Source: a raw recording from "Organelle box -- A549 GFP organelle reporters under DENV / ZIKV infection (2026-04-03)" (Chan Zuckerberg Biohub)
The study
Live A549 human lung adenocarcinoma cells, each well carrying one of six GFP-tagged organelle markers, were imaged in 3D every 6 h on a spinning-disk confocal, either uninfected (two wells) or infected with dengue or Zika virus. For this marker there are 9 Zika fields (well D3), 9 dengue fields (C3) and 17 uninfected fields (A3, B3).

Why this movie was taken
It is one field of the Zika well, part of a collection for following organelles and cell shape during infection; it was not chosen for what it shows. Left: GFP-tagged PNPLA2, a lipid-droplet marker, as a maximum projection that may not span the whole cell depth (gamma 0.7, fixed contrast, brightest parts may saturate). Right: label-free phase of the same field, one plane, reconstructed from brightfield. 0.352 µm per pixel, each panel about 210 µm wide. Only 4 frames, at 0, 6, 12 and 18 h after the first; filming began a few hours after virus was added, dose not given. No channel shows which cells are infected. Cells can move, divide or detach unseen between frames. Bleaching, drift and focus are uncorrected.

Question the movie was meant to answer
In a Zika-exposed well, do the PNPLA2 signal, cell shape or cell number change over 18 h, and if so, how and in which cells?

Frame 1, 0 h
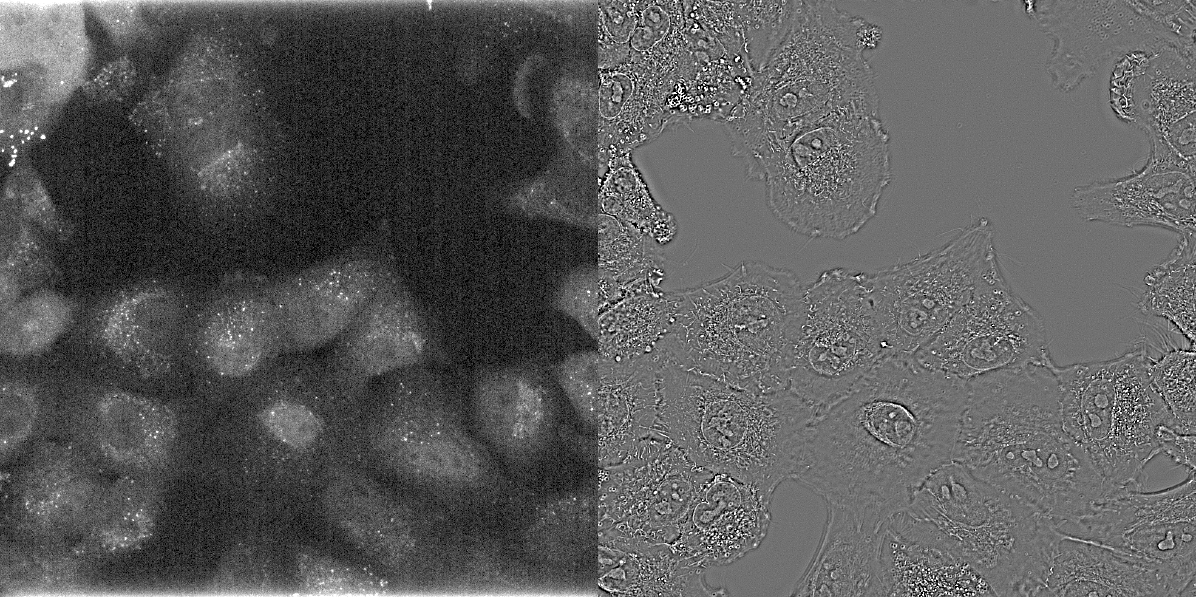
These A549 lung epithelial cells store surplus fatty acids as triglyceride in lipid droplets, which bud from the ER. PNPLA2 (adipose triglyceride lipase) docks on droplets and makes the first cut that frees those fatty acids for mitochondria, membrane synthesis and signalling. Its GFP signal therefore reports where the lipase sits, not how active it is or how much lipid is stored. Zika replicates on remodelled ER, and in other studies flaviviruses alter droplet number and consumption, so the time course asks whether lipase distribution, cell shape or survival shift.

At this first time point, the cells form an incomplete epithelial sheet, mostly flat and well spread, with thin margins extending into open spaces and distinct nuclei and nucleoli in phase. PNPLA2 is divided between a diffuse pool and small puncta, often clustered beside the nucleus, probably on droplets. Cells differ widely: one at the upper left has strong diffuse signal and a group of much larger, brighter puncta nearby, while others are dim, which may reflect uneven expression or lipid load. Some cells are densely granular in phase, but those granules need not be droplets. No widespread rounding or lysis is evident, although early infection would not necessarily show, and infected cells cannot be identified.

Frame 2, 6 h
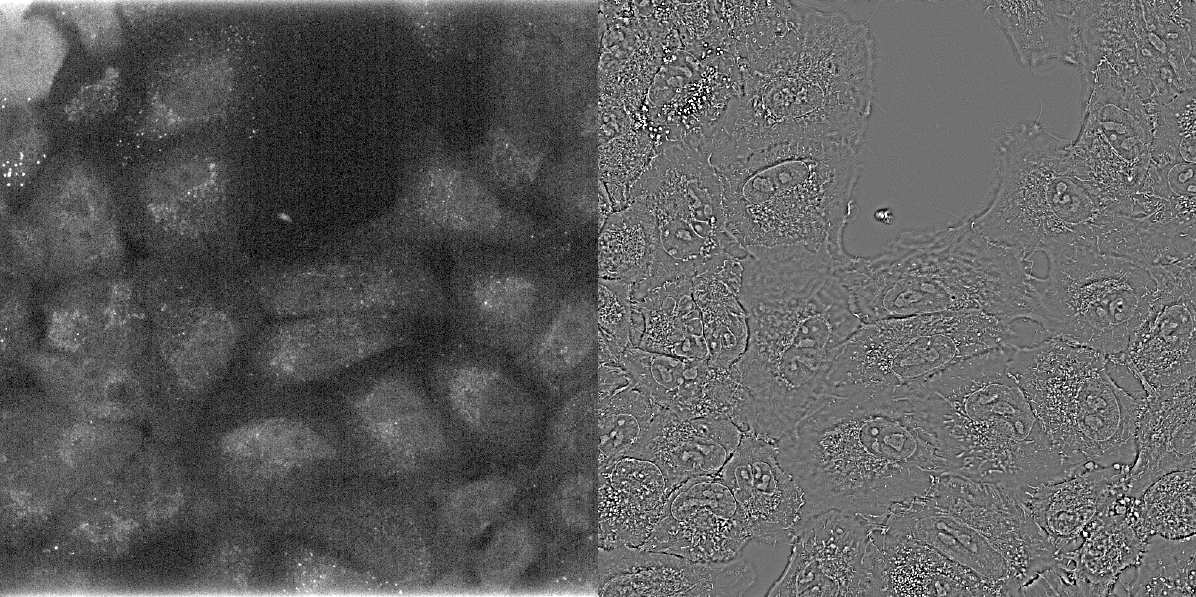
The cells are closing the sheet. Over 6 h, cells from both sides have moved and spread into the open space, so the broad gap across the middle is now one smaller bay bordered by thin, flat lamellae. A549 cells normally migrate this way when they have a free edge, so this needs no viral explanation, and uninfected fields close their gaps too. More cells now occupy the field, but movement from outside or unseen divisions could account for that.

Distinct PNPLA2 puncta are fewer and fainter in many central cells, about 40% fewer per area covered by cells, leaving mostly diffuse signal. Lipase may have left droplets, or droplets may have shrunk through lipolysis; a focus shift, bleaching, a brighter background or the arrival of different cells could also explain it. Puncta also thin out in uninfected fields, so Zika need not be involved. The large puncta at the upper left persist, so any loss is not uniform. In some cells, including two abutting neighbours at the left that look like recent sisters, PNPLA2 forms a compact textured patch on one side of the nucleus, over the densest phase granules. Granules elsewhere carry little lipase, so the two only partly match.

One small body in the gap, bright in both channels, could be a shed cell fragment. Nuclei look intact, without widespread rounding.

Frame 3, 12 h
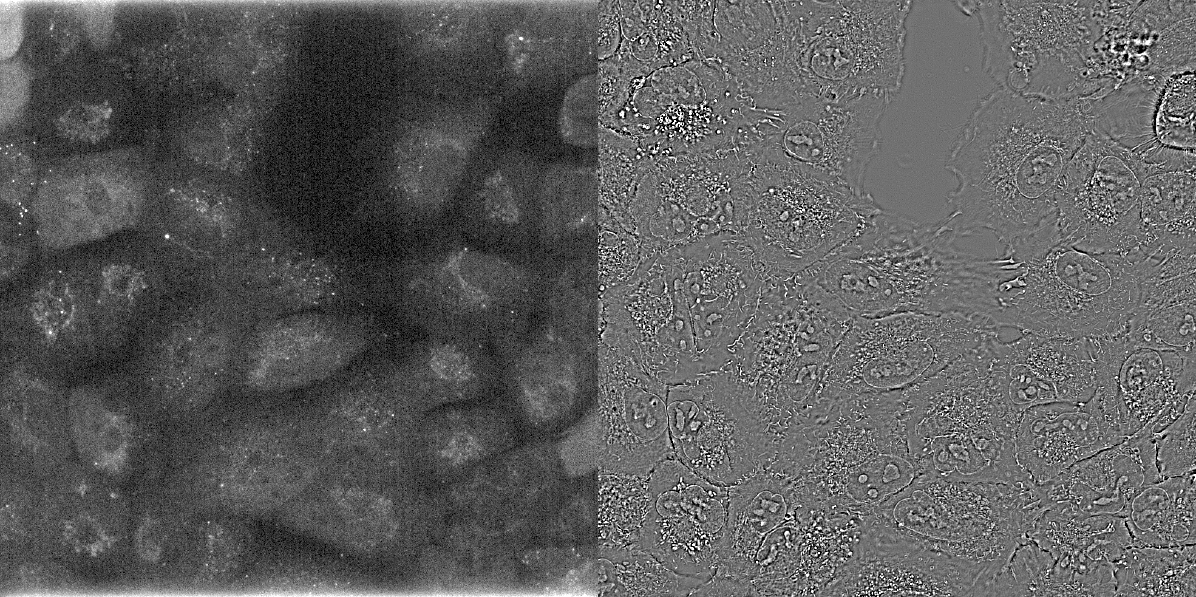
The sheet keeps closing: cells on both flanks have spread inward, leaving the bay as a narrow channel. Below it, taut parallel processes span two cells, probably adhesive or retraction fibres under tension.

PNPLA2 stands out in several cells as a compact, textured patch beside the nucleus, over the cluster of phase granules, most clearly in two neighbours at the left. The same two appear to have carried such patches at 6 h, and a dim cell at the upper left has had one since 0 h; they now contrast more because the cells have spread and the surrounding signal is dimmer. Lipase on clustered droplets, or on membranes near the Golgi, would fit. Zika replication vesicles gather on one side of the nucleus in A549 cells in other work (PMC13288479), but uninfected cells here carry similar patches, so a patch does not mark infection. Fine puncta are distinct in some central cells, though across the field they are no denser than at 6 h.

At the upper right, one cell has rounded up, with fibres still tethering it and bright diffuse PNPLA2, partly because it is thicker. It may be entering mitosis or detaching. A coarse, refractile clump nearby, carrying bright PNPLA2 puncta, could be a dying cell, debris or a heavily vacuolated cell. Most other cells stay spread with intact nuclei, so there is no widespread cytopathic effect.

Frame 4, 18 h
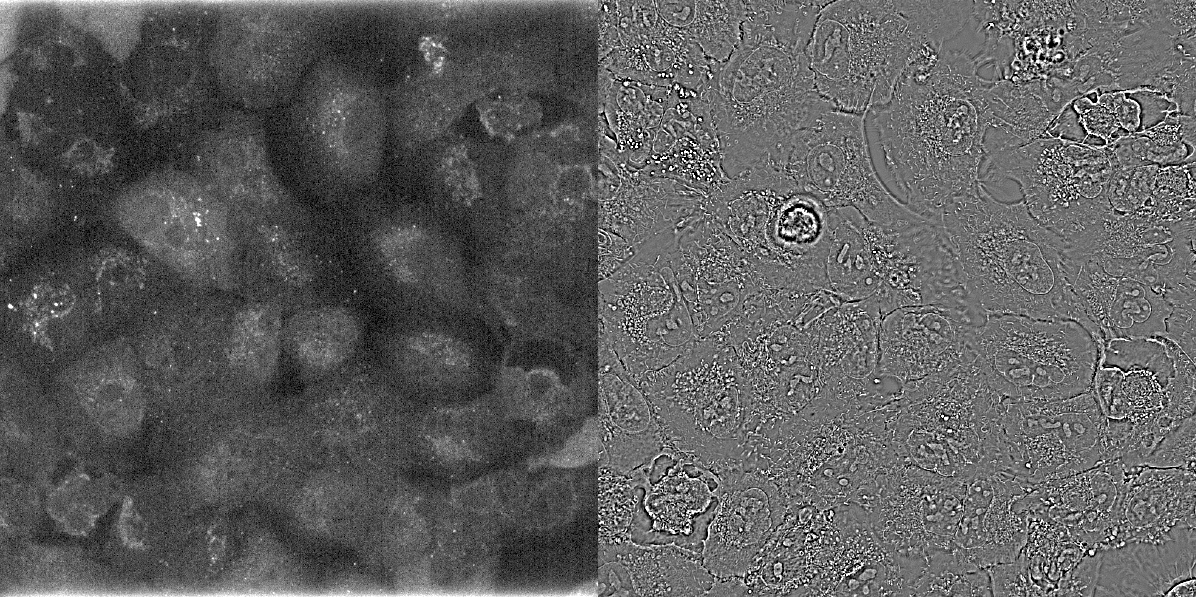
The sheet has all but closed, leaving only slivers where the channel was, but within it three separated cells (upper right, right margin, lower left) have contracted. Each has pulled in to a ragged, refractile mass ringed by a thinly covered or bare margin and still tethered to its neighbours. PNPLA2 lines parts of the shrunken bodies' edges, and in the two at the right margin and lower left it is no brighter than in the cells that lay there at 12 h. At the lower right corner another cell, cut by the field edge, has also drawn in, exposing a fibre-marked margin. This may be early death or a reversible contraction; neither fragmentation nor lysis is seen. In other work Zika left wild-type A549 sheets confluent for six days but killed cells lacking the sensor RIG-I (PMC7349056), so death this early is not the default expectation.

Two of the three lie where cells with PNPLA2 beside the nucleus lay at 12 h. The two patched neighbours at the left remain spread, however, as do uninfected cells with such patches, so the patch does not predict contraction.

A brightly diffuse cell now shows large PNPLA2 puncta, but the brightest coincide with a round refractile body, perhaps debris on or inside it, so they need not be its own droplets. The refractile clump at the upper right persists with bright puncta. The cell rounded at 12 h may be the contracted one at the upper right, about 25 µm further in, but this is unproven. Most cells remain flat. Uninfected fields also contain contracted, tethered cells, though none as ragged in the three examined at 18 h, so a viral cause is open.

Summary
A549 cells store fatty acids as triglyceride in ER-derived lipid droplets, and PNPLA2 docks on droplets to start their breakdown. Its GFP signal shows where the lipase sits, not its activity or the amount of lipid.

At 0 h the cells formed an incomplete sheet, with PNPLA2 split between a diffuse pool and puncta, many near nuclei, at levels that differed widely between cells. By 6 h, cells had spread from both sides into the gap, and distinct puncta were about 40% fewer per area covered by cells; they stayed near that level. Some cells held PNPLA2 in a compact patch beside the nucleus, over a cluster of phase granules, most clearly at 12 h but present earlier. By 12 h the gap was a narrow channel, one cell had rounded and a refractile clump lay nearby.

By 18 h the gap was nearly closed, but three separated cells had contracted into ragged, tethered masses, and another had drawn in at the field edge. Most neighbours stayed flat with intact nuclei.

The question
The movie answers this partly. PNPLA2 puncta became sparser early, but three uninfected fields lost puncta as well, by about 27–61% per covered area over 18 h against about 37% here, so this is not evidence of infection. The juxtanuclear patches are not new at 12 h, and an uninfected pair carries similar ones throughout, from 0 to 18 h. One of the two patched neighbours at the left carried coarser, brighter puncta at 18 h. Focus, bleaching, rising background and cell turnover limit comparison between frames. Most cells kept a spread shape. The field filled with cells, most obviously from 0 to 6 h, as gaps in uninfected fields also did; migration and unseen division cannot be separated, so no net loss is evident. The clearest candidate for a viral effect is the ragged contraction at 18 h: a second Zika field showed similar cells, and three uninfected fields did not, although they held smoother, angular contracted cells. With so few fields, one Zika well and no infection marker, the movie cannot show whether Zika caused it.

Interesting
1. PNPLA2 patches sit on one side of the nucleus, over granule clusters, in some cells and not their neighbours. They could be droplets or lipase-bearing membranes gathered near the Golgi and microtubule-organising centre, perhaps freshly arranged after division, since the pair at the left look like sisters. Zika replication vesicles also gather on one side of the nucleus in A549 cells (PMC13288479), but uninfected cells here show such patches too. The pattern is clear, its cause unknown. Staining for viral NS3 or double-stranded RNA, Golgi, ER and neutral lipid, with blind scoring in both wells, would test this.

2. Three contracted cells stay tethered within an otherwise intact sheet. This could be asynchronous virus-induced death, background death with incomplete extrusion, or a reversible contraction. The contraction is clear; death is unproven. Wild-type A549 sheets stayed confluent for six days of Zika infection in one study (PMC7349056), which argues for caution. Imaging every few minutes with caspase and membrane-permeability dyes plus an infection reporter would separate these.

3. Bright PNPLA2 puncta coincide with refractile bodies at 18 h, one of them round and overlying a spread cell. Neighbours may be engulfing lipase-bearing debris, or the bodies may merely lie on top. I am unsure. Optical sections with membrane and lysosome markers, and co-culture with unlabelled cells, would tell.

